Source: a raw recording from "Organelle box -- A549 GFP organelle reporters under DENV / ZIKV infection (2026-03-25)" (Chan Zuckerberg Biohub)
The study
Live A549 human lung adenocarcinoma cells, each well carrying one GFP-tagged organelle marker (NPM1, H2BC21, ACTB, SLC3A2 or G3BP1), were imaged in 3D every 6 hours on a spinning-disk confocal in two uninfected wells, a Dengue-virus well and a Zika-virus well.

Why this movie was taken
It is one uninfected control field (well A5) for the G3BP1 marker, one of 17 control fields from two wells, to be compared with 9 Dengue and 9 Zika fields. Fields of one well may overlap and are not independent replicates. Left: GFP-tagged G3BP1, a stress granule marker, as a maximum projection that may not span the cells' whole depth, reduced in size, gamma 0.7, with fixed contrast; the brightest parts can saturate. Right: label-free phase, one plane, reconstructed from brightfield. There is no nuclear or membrane channel. Scale 0.353 µm per pixel. Four frames at 0, 6, 12 and 18 h after the first; no virus was added to this well. Cells can move, divide or detach unseen between frames. Bleaching, drift and focus are not corrected. The field was not chosen for what it shows and may be uneventful.

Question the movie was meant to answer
Without virus, how is G3BP1 distributed in the cells, and do its distribution, its brightness or the cells' shape and number change over 18 h?

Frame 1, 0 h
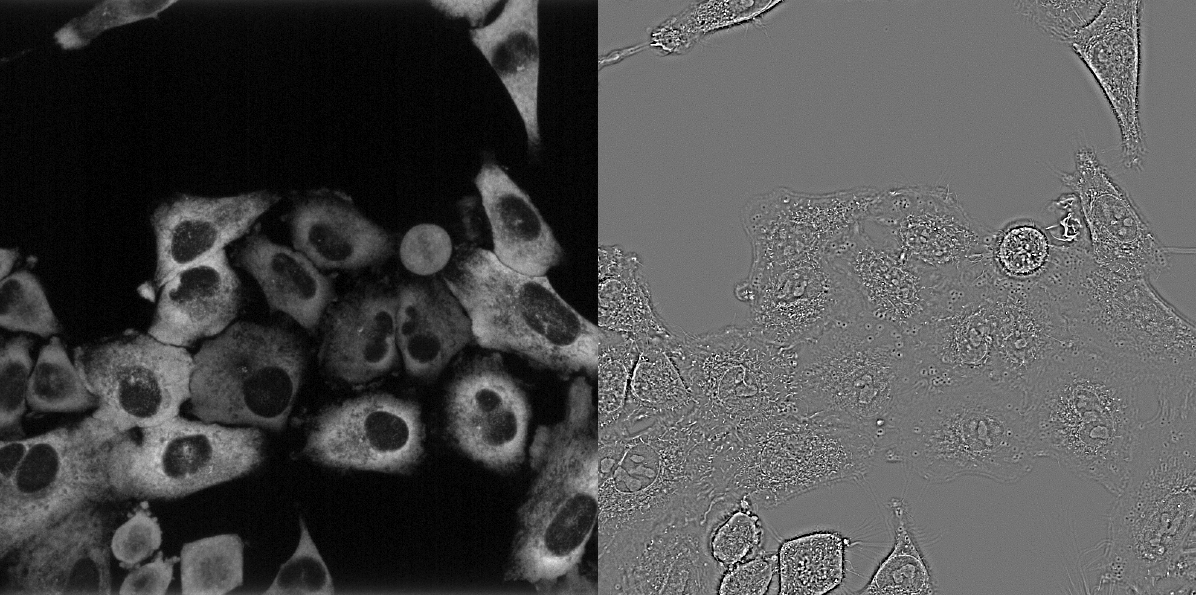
These A549 lung carcinoma cells carry GFP-tagged G3BP1, an RNA-binding protein that in unstressed cells is mostly dispersed in the cytoplasm. From other work, when stress stalls translation initiation, ribosome-free mRNA accumulates and G3BP1 crosslinks it into stress granules. Flaviviruses can interfere with this assembly [PMC6613768], so this virus-free well tests whether culture and imaging alone alter G3BP1 over 18 h.

The cells now appear unstressed: G3BP1 fills the cytoplasm diffusely, is largely excluded from nuclei, and forms no clear stress granules. Fine dark mottling in the cytoplasm is probably organelles or vesicles that exclude the protein. Faint flecks over some nuclei could be nuclear G3BP1 or cytoplasm above or below them in the projection. Neighbouring cells differ in brightness, probably through unequal expression, although flatter cells also look dimmer.

Most cells are spread in an incomplete sheet beside open substrate, where they have room to migrate and divide. Several nuclei look lobed or split, including those of two adjoining dim cells and a brighter neighbour; earlier division errors or simple folding could explain them. One smooth, spherical cell about 18 µm wide has G3BP1 throughout except for a faint, irregular darker band across its middle; it is probably in mitosis, with its nuclear envelope broken down and the chromosomes excluding the protein, but a detaching cell cannot be excluded. Two small, touching cells with beaded edges, off the main sheet, already have faint nuclei and are probably daughters respreading after a recent division.

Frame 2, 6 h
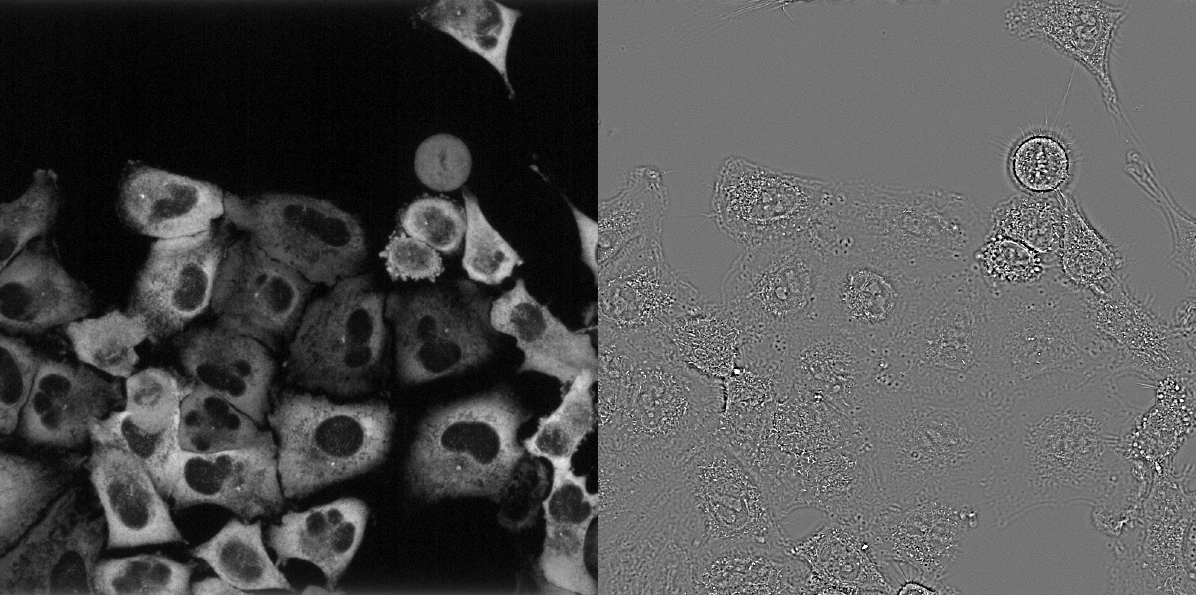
The cells keep G3BP1 dispersed while they divide, spread and rearrange, so six hours of culture and imaging have not triggered an obvious stress response. Many cells show one or a few tiny G3BP1 spots beside the nucleus, but similar flecks existed at 0 h; they could be small granules, protein near the centrosome or autofluorescent lysosomes.

One round cell, about 20 µm wide, is now convincingly mitotic: a thin bar with about 30% less G3BP1 crosses its centre, matching a bar in phase, as expected for chromosomes aligned at metaphase and seen edge-on. Fine retraction fibres still anchor it. It is probably not the earlier round cell, since mitosis usually lasts about an hour; two small, blebbing cells now touch at that cell's former position and are probably its daughters. Within the sheet, two more compact cells meet at a raised edge and have small, irregular nuclei, one curved like a crescent, that only partly exclude G3BP1. They are probably also daughters, rebuilding their nuclei after division.

More cells are visible, about 38 against 27, through division, migration or both. Several have nuclei split into lobes or separate bodies, which probably reflects faulty chromosome segregation, although six-hour gaps hide whether these cells formed here or moved in.

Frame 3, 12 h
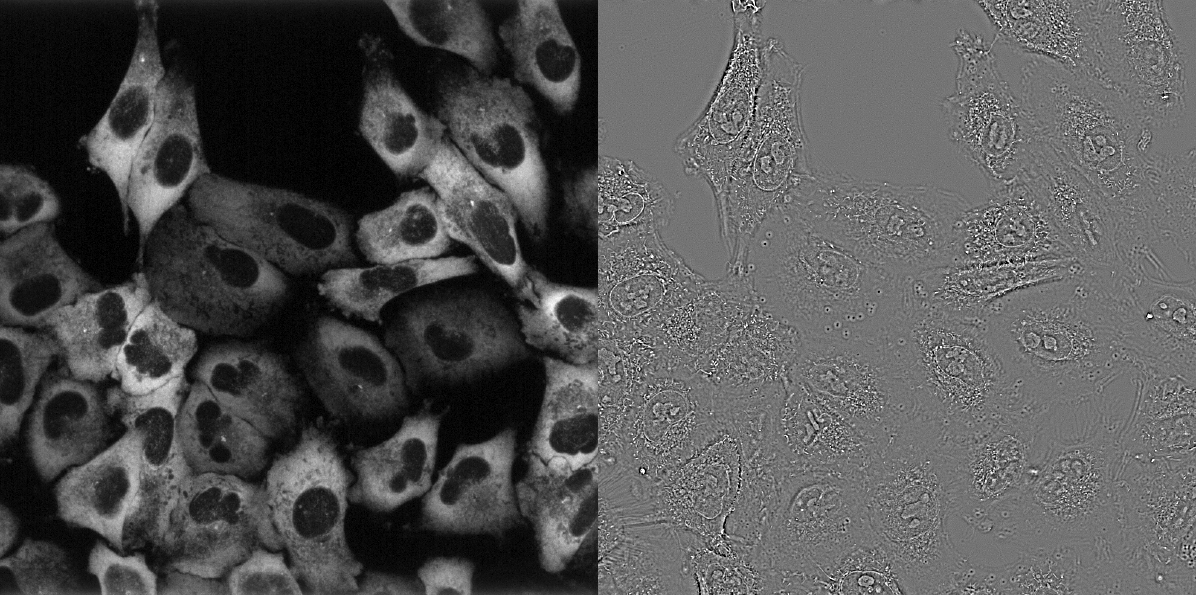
The cells remain unstressed at 12 h: G3BP1 still fills the cytoplasm without scattered large granules, and its typical level is within a few percent of that at 6 h. Many cells have only one or two small spots, often beside the nucleus. Stress granules usually form as many spots per cell, so a centrosome-associated pool or autofluorescent lysosomes seem likelier, though small granules remain possible.

The round metaphase cell is gone, and no cell is rounded in mitosis now. It probably divided and its daughters respread, but six hours hides which cells they are. The two compact, blebbing cells beside it have probably flattened into the angular cell and the elongated one now there, rebuilding adhesions as cells do after division. Close to the other compact pair's place in the sheet lie two bright, spread cells with deeply lobed nuclei; if they are that pair, their nuclei probably re-formed lobed after division.

Two bright cells from the sheet's edge have probably migrated some 40 µm into the open substrate, where two spindle-shaped cells now trail tapered tails. The two dim neighbours seen since 0 h keep their places and low G3BP1 level, but their nuclei now look single, one oval and one indented. They are probably the same cells, so some apparent lobing reflects nuclear folding or orientation rather than lasting division errors.

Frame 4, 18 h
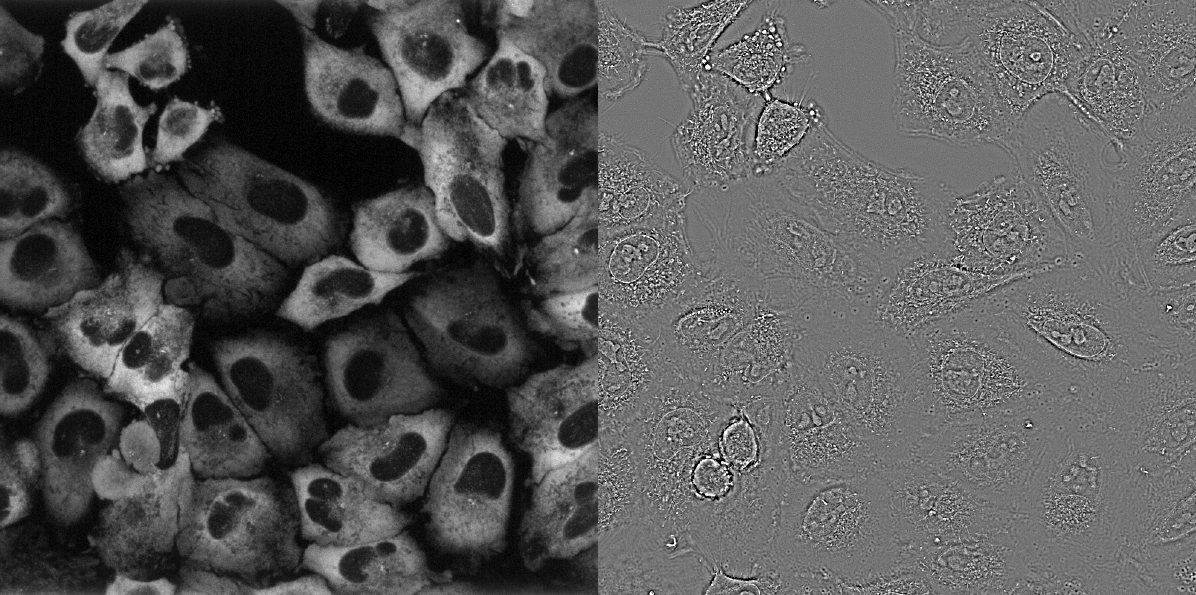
The cells end the 18 h still without scattered stress granules: G3BP1 remains diffuse and its brightness is broadly similar, so culture and imaging have caused no clear stress response. The bright spots beside the nuclei of two central cells have faded while other cells show spots, so they are not fixed deposits, though they may have left the projected depth.

Where two spindle-shaped cells bordered open substrate, four smaller cells now lie. Both probably divided, although migration could explain some; two are compact and edged with beads, as in respreading cells. Elsewhere cells have broadened and closed most gaps between neighbours, and they now cover about 62% of the field against 52% at 12 h. The elongated cell near the centre has broadened and withdrawn its narrow rear by about 20 µm, with its nucleus moving the same way; thin fibres like those already at its tip lie behind it, probably remnants of that tail.

Two touching spheres, each about 14 µm wide, sit over the sheet with G3BP1 throughout and no clear nucleus. They are most likely late-mitotic daughters: they are equal in size, together about the volume of one 18 µm mitotic cell, and the thick triangular cell that lay there at 12 h is no longer recognisable. Fragments of a dying cell remain possible. The bright neighbours above them still have lobed nuclei, suggesting stable defects there.

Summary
G3BP1 is an RNA-binding protein that normally stays dispersed in the cytoplasm. Known work shows it condensing with stalled mRNA into stress granules when translation initiation is blocked. These A549 cells kept it diffuse and mostly outside the nucleus at 0, 6, 12 and 18 h, while they grew and rearranged. At 0 h an incomplete sheet bordered open substrate, one round cell was probably in mitosis, and two small beaded cells were probably new daughters. At 6 h another round cell was convincingly in metaphase, with its chromosome plate excluding G3BP1, while two compact blebbing cells beside it were probably respreading and a second compact pair in the sheet was probably rebuilding its nuclei. By 12 h the metaphase cell was gone, the compact cells had probably flattened, and spindle-shaped cells extended into open substrate. By 18 h four smaller cells lay where two of these had been, probably after division, and the sheet had closed most gaps. Two touching, equal spheres over the sheet were most likely late-mitotic daughters, though dying fragments remain possible. The cells therefore remained proliferative and motile without an obvious stress response.

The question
Without virus, G3BP1 is diffuse in the cytoplasm in all four frames, with roughly a sixth of the cytoplasmic signal over nuclei and at most a few tiny spots in most cells. Its distribution does not clearly change. Cells differ in brightness, but the median over cell-covered area varies by only a few percent across 18 h; bleaching is uncorrected, so small opposing changes could cancel. Visible cells, counted by eye and including those cut by the edge, rise from about 27 to 45, and coverage rises from about 38% to 62% of the field, through division, migration, spreading or a mixture. Shapes change with rounding, respreading and elongation.

The movie answers the question well for the absence of widespread stress granules at the sampled times. Two other control fields, one from each well, look alike, whereas one Zika and one Dengue field show cells with many bright G3BP1 foci by 12 and 18 h, so the reporter can reveal foci when they form. Six-hour gaps could still hide short-lived granules, and three fields cannot represent all controls.

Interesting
1. Many cells have lobed or multi-part nuclei. Two bright cells with lobed nuclei at 12 and 18 h probably come from the compact, recently divided pair at 6 h, which fits faulty segregation or nuclear re-formation; two dim cells instead seem to go from two-part to single nuclei, which fits folding. I am confident of the shapes but not the cause. A DNA and lamin label, imaged every few minutes through division, would test this.

2. Small G3BP1 spots beside nuclei appear and fade in individual cells. They could be a centrosomal pool, tiny granules or autofluorescent lysosomes. Confidence is low. Untagged cells, pericentrin, LAMP1 and poly(A) RNA labelling would separate these, with arsenite as a positive control for granules.

3. The round cells at 0 and 6 h show no granules and have intermediate G3BP1 brightness: below the brightest flat cells but well above the dimmest. Since a thick round cell might be expected to look bright in projection, G3BP1 may be diluted as it enters the former nuclear space, or these cells may simply express less. Confidence is low. Following G3BP1 concentration and cell volume in the same cells through mitosis would decide.

